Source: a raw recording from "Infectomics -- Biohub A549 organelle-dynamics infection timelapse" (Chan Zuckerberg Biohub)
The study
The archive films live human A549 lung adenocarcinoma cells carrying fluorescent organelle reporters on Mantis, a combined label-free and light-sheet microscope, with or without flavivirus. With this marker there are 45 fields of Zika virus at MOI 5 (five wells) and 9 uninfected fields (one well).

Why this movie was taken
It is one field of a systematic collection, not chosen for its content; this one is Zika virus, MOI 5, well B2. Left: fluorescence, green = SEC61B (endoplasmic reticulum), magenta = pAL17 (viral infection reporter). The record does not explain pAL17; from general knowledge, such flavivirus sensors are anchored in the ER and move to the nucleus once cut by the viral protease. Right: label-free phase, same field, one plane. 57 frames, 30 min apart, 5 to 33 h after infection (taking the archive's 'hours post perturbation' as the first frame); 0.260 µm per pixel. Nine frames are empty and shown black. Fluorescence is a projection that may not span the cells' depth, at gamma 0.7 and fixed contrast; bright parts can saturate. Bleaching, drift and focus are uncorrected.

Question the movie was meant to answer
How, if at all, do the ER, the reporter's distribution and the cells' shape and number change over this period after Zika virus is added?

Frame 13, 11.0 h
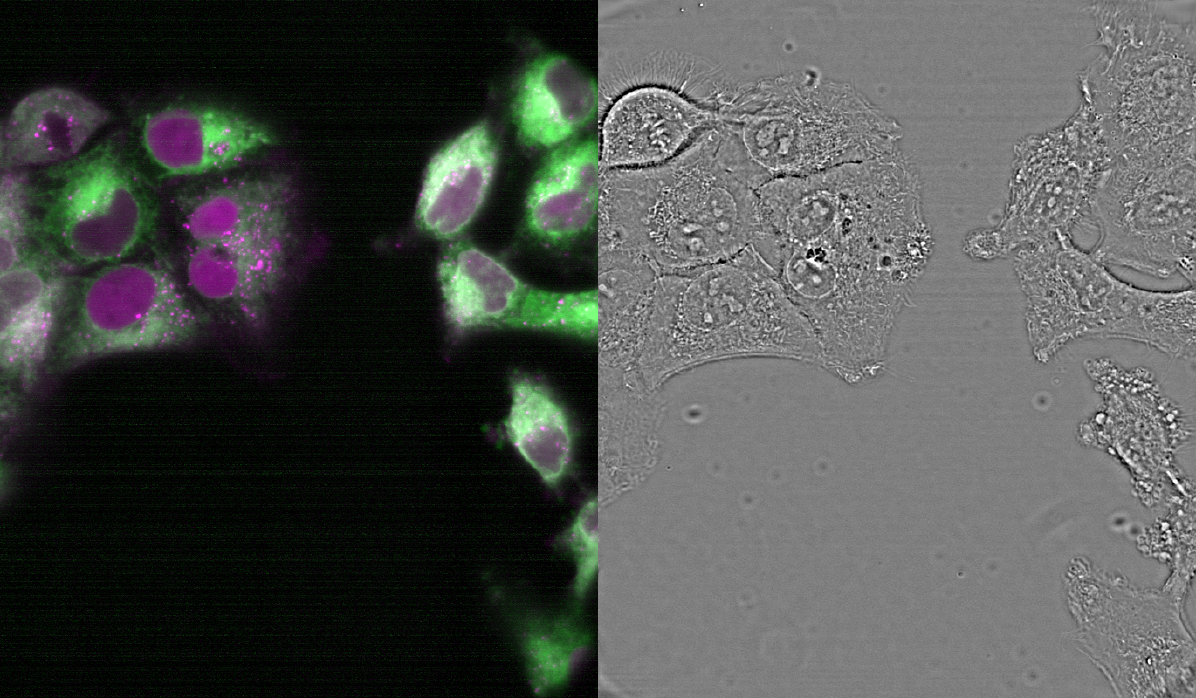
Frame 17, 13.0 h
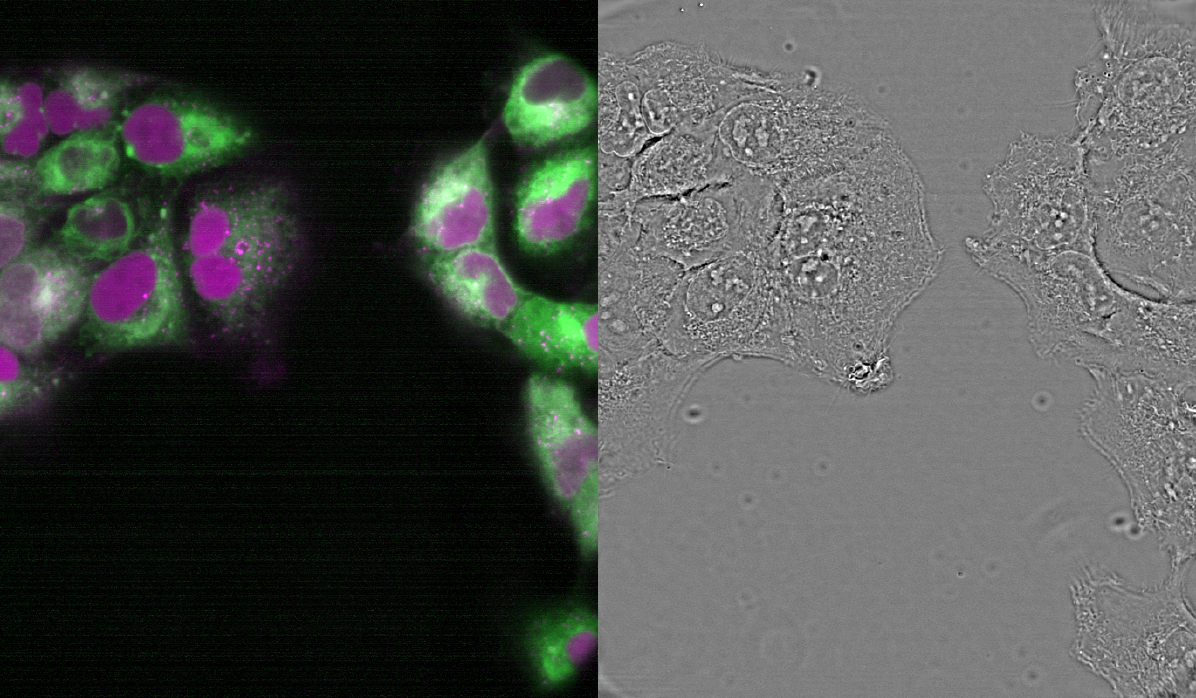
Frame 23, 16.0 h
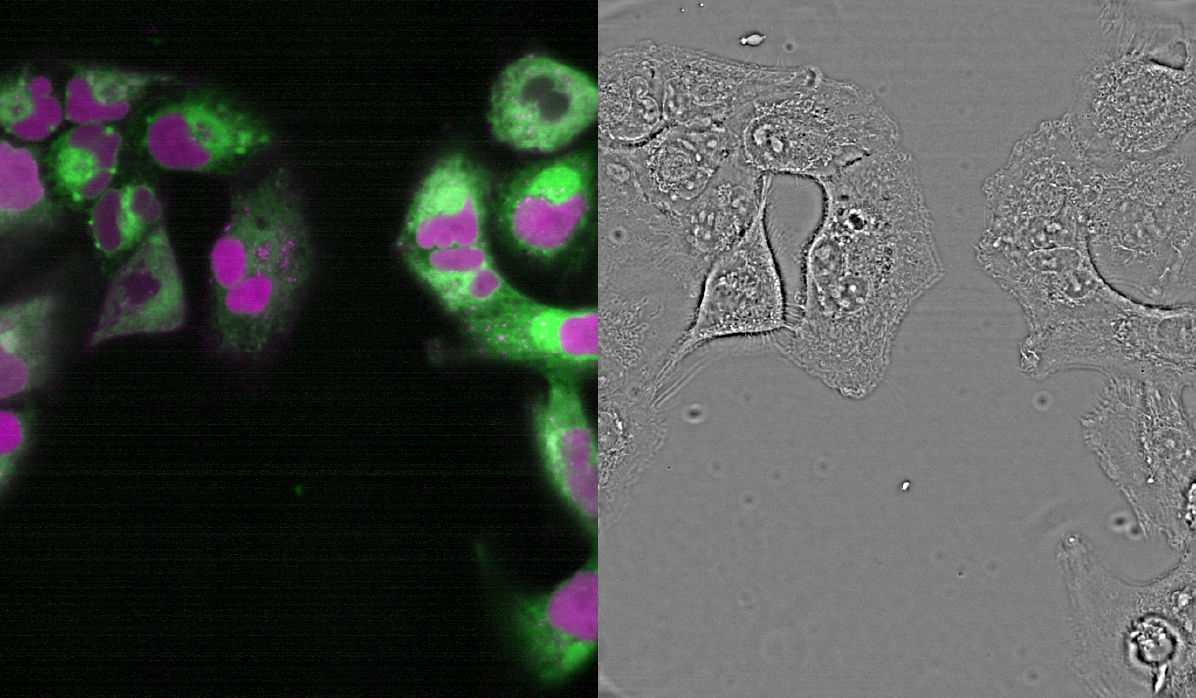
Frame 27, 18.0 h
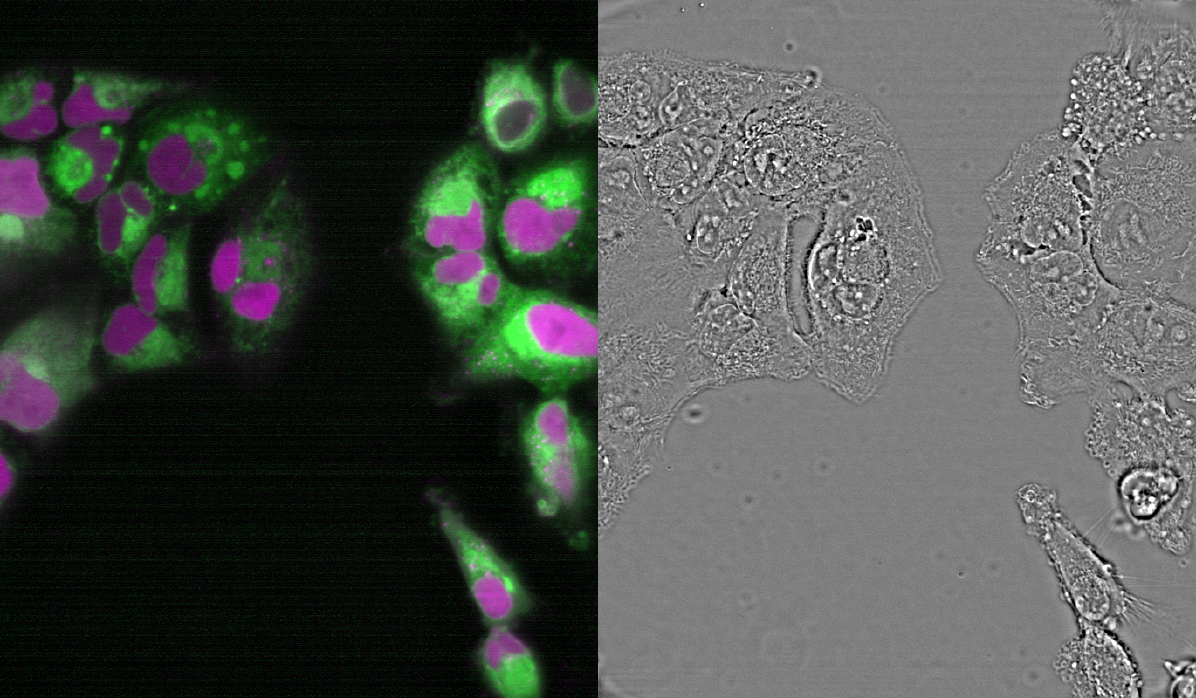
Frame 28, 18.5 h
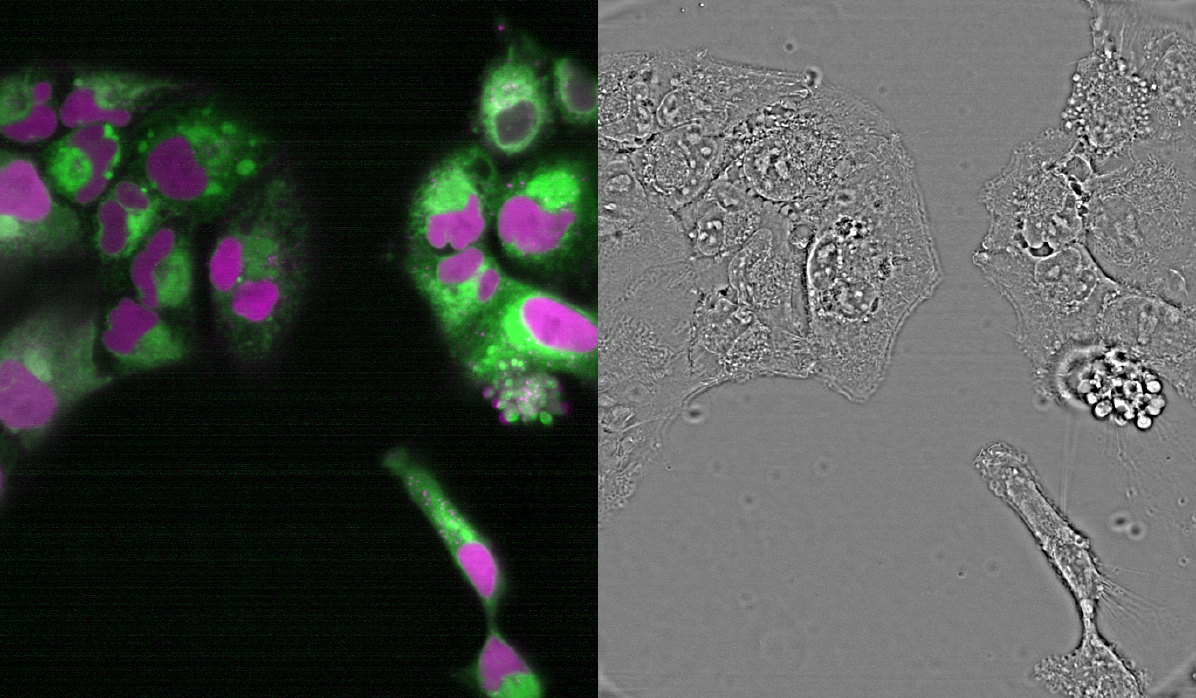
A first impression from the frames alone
One interphase nucleus appears to be pinched into two bodies beside the ER mass, without mitosis, and stays split for about 19 h. Seen: after the ~10 h division this daughter has one smooth oval nucleus outlined by SEC61B (10.5 h). It is notched at 11-12 h and C-shaped around an SEC61B-rich pocket at 13.0 h. By 13.5 h it is one large and one small pAL17-positive profile. The two profiles separate by 16 h and later sit at opposite ends of dense ER (26.5-33 h). No rounding or chromosome plate is seen in between. Both bodies hold pAL17, so both probably have import-competent envelopes. A small SEC61B-bright dot lies at the junction around 17-18.5 h and could be a membrane bridge. The notes describe the indentation but not the split. Inference: a growing, stiff ER compartment or its microtubules may divide a soft post-mitotic nucleus. If this is real fission, Zika's nuclear deformation could create binucleate or micronucleated cells without mitosis. The alternative is a horseshoe nucleus joined outside the imaged depth.

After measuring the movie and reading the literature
Nucleus looks split but stays joined for hours
In one Zika-infected lung cell, a newly formed nucleus folds beside a growing mass of endoplasmic reticulum into two lobes that look separate, but a neck of reporter signal still links them about 12 hours after the reported split, so true splitting is not shown.

The tests that would decide this, a 3D stack, a chromatin or lamina label, bleaching one lobe, and a counted rate, could not be run. The movie is a projection that may miss depth: it can hide a neck, and it can also fake one by adding out-of-plane light.

One cell was followed. It divides at about 9.5-10 h and its lower daughter re-forms one smooth oval nucleus (frame 12), which is notched within an hour, C-shaped by 13 h and two-lobed by 13.5 h. No further mitosis is seen. The reader saw this correctly.

The claim of two bodies is not supported. In the merged picture SEC61B-bright ER masks the narrow place; pAL17 alone shows a neck. From frame 28 the neck exceeds reporter in similarly bright ER in 12 of 13 frames; frame 30 fails. Against blur it is clear in two of five usable frames, 41 and 43, at about three times the prediction with the lobes 6.5-8.8 µm apart. It is weak at 46 and 54 and absent at 57 (0.169 against 0.152). Two further nulls exceeded the neck and were judged invalid. So the nucleus was probably continuous until about 26 h, roughly 12 h after the supposed split. Late severing remains possible.

One cell in each of three other infected wells looks similar. In A3 two profiles at frames 42-45 are a continuous bar before and after, so two profiles need not mean fission. In A4 a connection is visible after apparent separation. B4 speaks against a general rule of persistent necks: its neck falls from 90% at frame 26 to 17-20% from frame 40, not above blur. It is dim, and fission is not established there either.

Cause is untested. Notched daughters and a deeply cleft nucleus also appear in an uninfected field, without an ER mass. Moulding by the viral ER compartment fits the nearest paper opened, PMC8699624, which reports a perinuclear compartment and a bean-like nucleus. Interphase deformation by cytoskeletal forces is also known. What is new here is only the time course of one nucleus.

The record has no paper, and limited open-literature searches found no report of flavivirus nuclear splitting. The finding is best read as an extreme form of a known deformation. The B4 cell's raw stack at frames 26-44 is the most useful next look.

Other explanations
(1) True fission by 13.5-16 h: about 4%; the neck at 25-26 h argues against unless bodies re-fused. (2) Late severing after about f44: about 30%; the neck/blur ratio falls from 3 to 1.1, but the lobes are also closer, so the test loses power. (3) Abnormal mitosis giving two nuclei: about 3%; frame 12 shows one smooth nucleus. (4) Lobulation intrinsic to A549 rather than viral: about 30% as a major cause; uninfected A2 fov2 has notched daughters (frames 8-14) and a nucleus that is cleft or double at 12-24. (5) Overlapping neighbour: under 3%. (6) The neck is blur, out-of-plane light or ER-bound reporter: about 15% for f28-43, plausible for f46-57.

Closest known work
Nearest opened: PMC8699624 (passages). Zika gathers ER into a compartment beside the nucleus by 24 h (79% of cells) and the nucleus is 'typically distorted into a concave bean-like shape'. Same: ER mass and concave nucleus. Left as new: only a live time course of one nucleus going from smooth to dumbbell in A549; no split nuclei in the passages read.
PMC13517270 (passages opened): NS3 alone makes such a compartment; no nuclear splitting in passages returned.
PMC10754076 (abstract only): live imaging of flavivirus ER clusters converging beside the nucleus.
PMC9640912 (abstract only): cleavage reporter with ER imaging in dengue.
PMC5180086 (abstract only): Zika mitotic abnormalities in neural progenitors, a mitotic route.
PMC11647624 (passages opened): vimentin at the concavity of lobulated cancer nuclei, including TGFβ-treated A549; non-viral lobulation.
PMC12863304 (passages opened): paclitaxel and interphase nuclear deformation; cites Smith et al. 2021 (not opened) for fragmentation independent of division.
PMC10858565 (passages opened): 'amitotic' division in drug-treated A549; no virus.

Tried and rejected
Automatic lobe tracking jumped to neighbouring nuclei; its numbers are discarded and hand-placed seeds used. ER controls for frames 19-25 were contaminated by neighbouring nuclei (values at or above the neck in most of them) and give no evidence either way. Blur nulls at f39 and f50 exceed the neck and are judged invalid, as explained; before f39 the neck never drops below 75% of the lobes, so the null is undefined. No splitting rate was counted in infected versus uninfected fields: crowding differs and a projection cannot tell lobes from bodies. Seven literature searches turned up no flavivirus nuclear splitting.

